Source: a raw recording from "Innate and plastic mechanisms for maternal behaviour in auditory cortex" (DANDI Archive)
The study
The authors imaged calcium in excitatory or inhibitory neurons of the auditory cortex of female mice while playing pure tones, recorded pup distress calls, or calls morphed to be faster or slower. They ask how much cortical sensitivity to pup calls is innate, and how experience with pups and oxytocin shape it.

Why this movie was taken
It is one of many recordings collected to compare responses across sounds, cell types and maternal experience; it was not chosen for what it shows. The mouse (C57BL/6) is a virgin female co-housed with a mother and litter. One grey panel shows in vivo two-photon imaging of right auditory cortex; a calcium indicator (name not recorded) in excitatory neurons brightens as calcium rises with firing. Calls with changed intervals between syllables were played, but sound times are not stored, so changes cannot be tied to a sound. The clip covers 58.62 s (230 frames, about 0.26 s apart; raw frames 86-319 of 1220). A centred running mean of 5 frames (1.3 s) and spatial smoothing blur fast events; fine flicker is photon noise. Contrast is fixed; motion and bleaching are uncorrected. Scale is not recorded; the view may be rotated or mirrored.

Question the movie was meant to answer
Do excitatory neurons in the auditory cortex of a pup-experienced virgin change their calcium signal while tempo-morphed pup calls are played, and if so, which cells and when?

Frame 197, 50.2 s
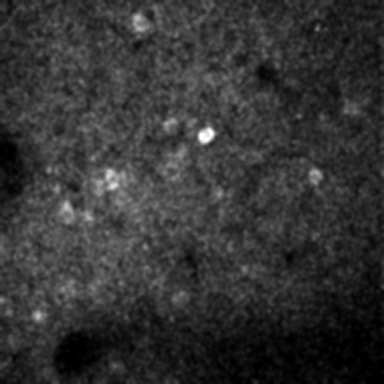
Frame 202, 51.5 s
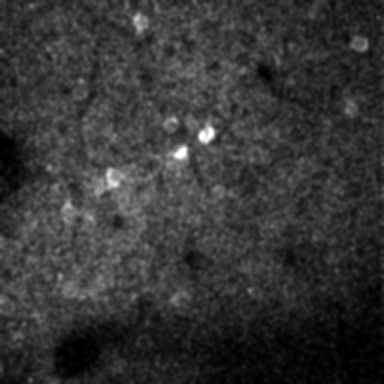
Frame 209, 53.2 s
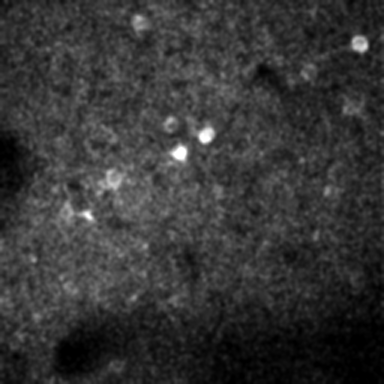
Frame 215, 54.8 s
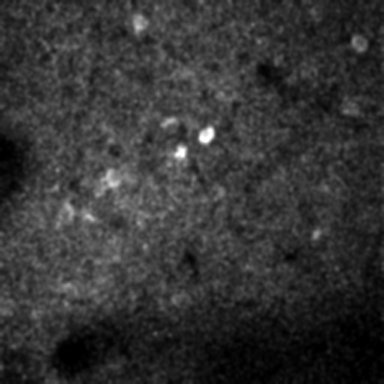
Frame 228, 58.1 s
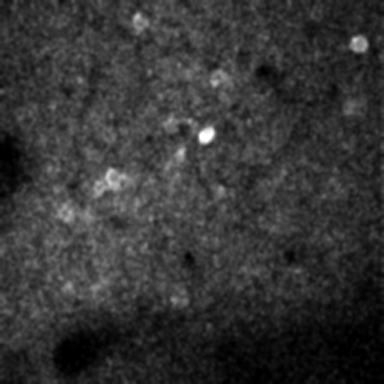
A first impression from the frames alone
The active set changes abruptly: usually quiet cells fire in sequence while the habitual responders fall silent. Seen: the round neuron and near-side body peak together near 50 s and fade by about 51 s. The middle neuron then jumps at 51.5 s, the distant soma climbs from about 51 to 53.8 s, the element beside the tapering cell rises at 52.7-53.5 s, a ring-like soma near the upper gap peaks near 53.8 s and a small body peaks near 54.5 s. Most of these cells showed little or no earlier event, and the habitual responders do not join. Peaks are spread over about three seconds, longer than the 1.3 s averaging alone would produce. Inference: a different sound variant, an arousal change or a spontaneous assembly replaced one active group with another. A single occurrence cannot separate these.

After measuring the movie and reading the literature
Quiet hearing-cortex cells flare together once
In one minute of imaging from one mouse hearing pup calls, seven usually quiet nerve cells or cell parts brightened within about two seconds, once, and because they did not brighten together in two other recordings of the same spot and chance overlap is not ruled out, this does not show one group of cells replacing another.

What could not be tested comes first: no sound times, pupil or running data, no raw frames, and only 234 of 1220 frames. The cause of what follows is therefore unknown, and the claim that one active set replaced another is not supported.

What is seen is real calcium. For most of the first 200 frames zero to two sites are active at once, with three or four in 14 of those frames. Near 51 s, seven sites rise within about two seconds: a middle neuron, a distant soma and a small spot at 51.4-51.7 s; the element beside the tapering cell, a ring near the upper gap and another spot at 52.9-53.1 s; a small body at 53.5 s. Five of the seven have no other event in the clip. Two steps about 1.5 s apart are suggested but not secure (p 0.066 with all seven). Movement stays mostly under half a pixel and fixed bright cells change by about one SD or less in the window, with a small dip in image correlation, so a depth shift is unlikely.

Is it more than coincidence? The tests disagree. Eight of 21 activity-selected sites are active at frame 208 against a shuffled maximum near 4.8 (p 0.0005-0.01), and 183 regions chosen from the earlier mean image give p<0.003. Stricter activity and onset tests give p 0.017-0.43; stricter blind regions fail in five of six tests; sites selected by activity outside the window are no more coactive than elsewhere. The excess comes from cells that fired once. Neuropil rises by about 2 SD at the same time. I put shared drive at 50% and chance at 35%. The running mean widens events, but equally in the shuffles.

The habitual cells' silence is not distinctive. All four are below threshold in 45% of frames and their gaps are as long earlier; through frames 202-217 the chance is 0.05. A longer span gives 0.003 but was chosen afterwards, the top cell rises weakly during the burst, and the bottom cell resumes at frame 230. Nine of 21 sites have their first event in the last 30 frames (p 0.019), so a later change cannot be excluded.

In two other recordings of the same field the set never fires together: at most one and two of seven members at once. Repeated sounds are already known to activate differing small ensembles in mouse auditory cortex (PMC12685297), and ensemble sizes vary widely (PMC6737089). This is at most one more example. The source record is silent on it and the paper could not be opened.

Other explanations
1. Chance overlap of independent sparse events, about 35%. For: the failed stricter tests above, many first-stage observations, single-event cells carrying the excess. Against: threshold-4 shuffles, the lenient blind ROIs, the simultaneous neuropil rise.
2. True replacement of one active set by another, with the habitual cells suppressed, about 7%. For: the 4 are below z 4 through 202-229 (chance 0.003, span chosen afterwards); 9 of 21 sites have their first event in the last 30 frames (p 0.019 for any such window). Against: ordinary gap lengths, all 4 off in 45% of frames, top cell z 3.9 in the window, bottom cell back at frame 230, 0 of 2 same-field recurrences.
3. Depth shift or motion, under 5%. For: the small image-correlation dip, ring cell -1.1 SD. Against: central and tapering cells steady in the window, small xy shifts, local rises with staggered onsets.
4. A particular tempo-morphed call: a sub-case of shared drive, not testable because sound times are not stored.
5. Processing: the 5-frame running mean widens events and blurs onsets by about 2 frames, so it can inflate the number active in one frame and merge onsets within a cluster. The shuffles keep the same event width, and the 5-6-frame gap between clusters is about the averaging window, so the gap is not made by it. The excerpt (234 of 1220 raw frames) could make cells look rare and the late change look like a switch.

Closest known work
Nearest opened: PMC12685297 (passages): repeated presentations of one sound in mouse auditory cortex activate differing small ensembles. Same: small, changing excitatory sets. Differs: tones with known times and many trials. What is left as new here is only one example, in a pup-experienced virgin hearing morphed calls, without timing.
PMC6737089 (passages opened): spontaneous and evoked ensembles of very variable size in mouse A1, as avalanches. Same: irregular multi-cell events. Differs: statistics over many events.
PMC8376248 (passages opened): stable and transient ensembles in visual cortex. Same: some ensembles appear in one session only. Differs: area, stimulus, duration.
PMC10499203 (passages opened): ongoing auditory cortex activity tracks locomotion; a possible cause, not testable here.
PMC8387235 (passages opened): pup-call plasticity with photometry and single units; no such event.
Not opened, titles and openings only: PMC2214813, PMC7459331, PMC4697675, on sparse sound responses, rare strong responders and discrete population states.

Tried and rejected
Median/MAD z missed often-active cells, so a photon-noise model was used. Depth shift: not favoured. Neuropil periodicity: no dominant period (29 s, 12% of power), so trial times could not be inferred. Recurrence of the set: 0 of 2. Neuropil-count coupling: r 0.30 in the main movie, 0.19 (p 0.08 and 0.11) in the two companions; the mask may leave residual site signal. Blind-ROI and outside-window tests were run after the first draft and weakened the burst claim. The two-cluster test is post hoc and fails at 0.05 with all 7 sites. A trace printout in a check used the wrong movie and was repeated in a check.

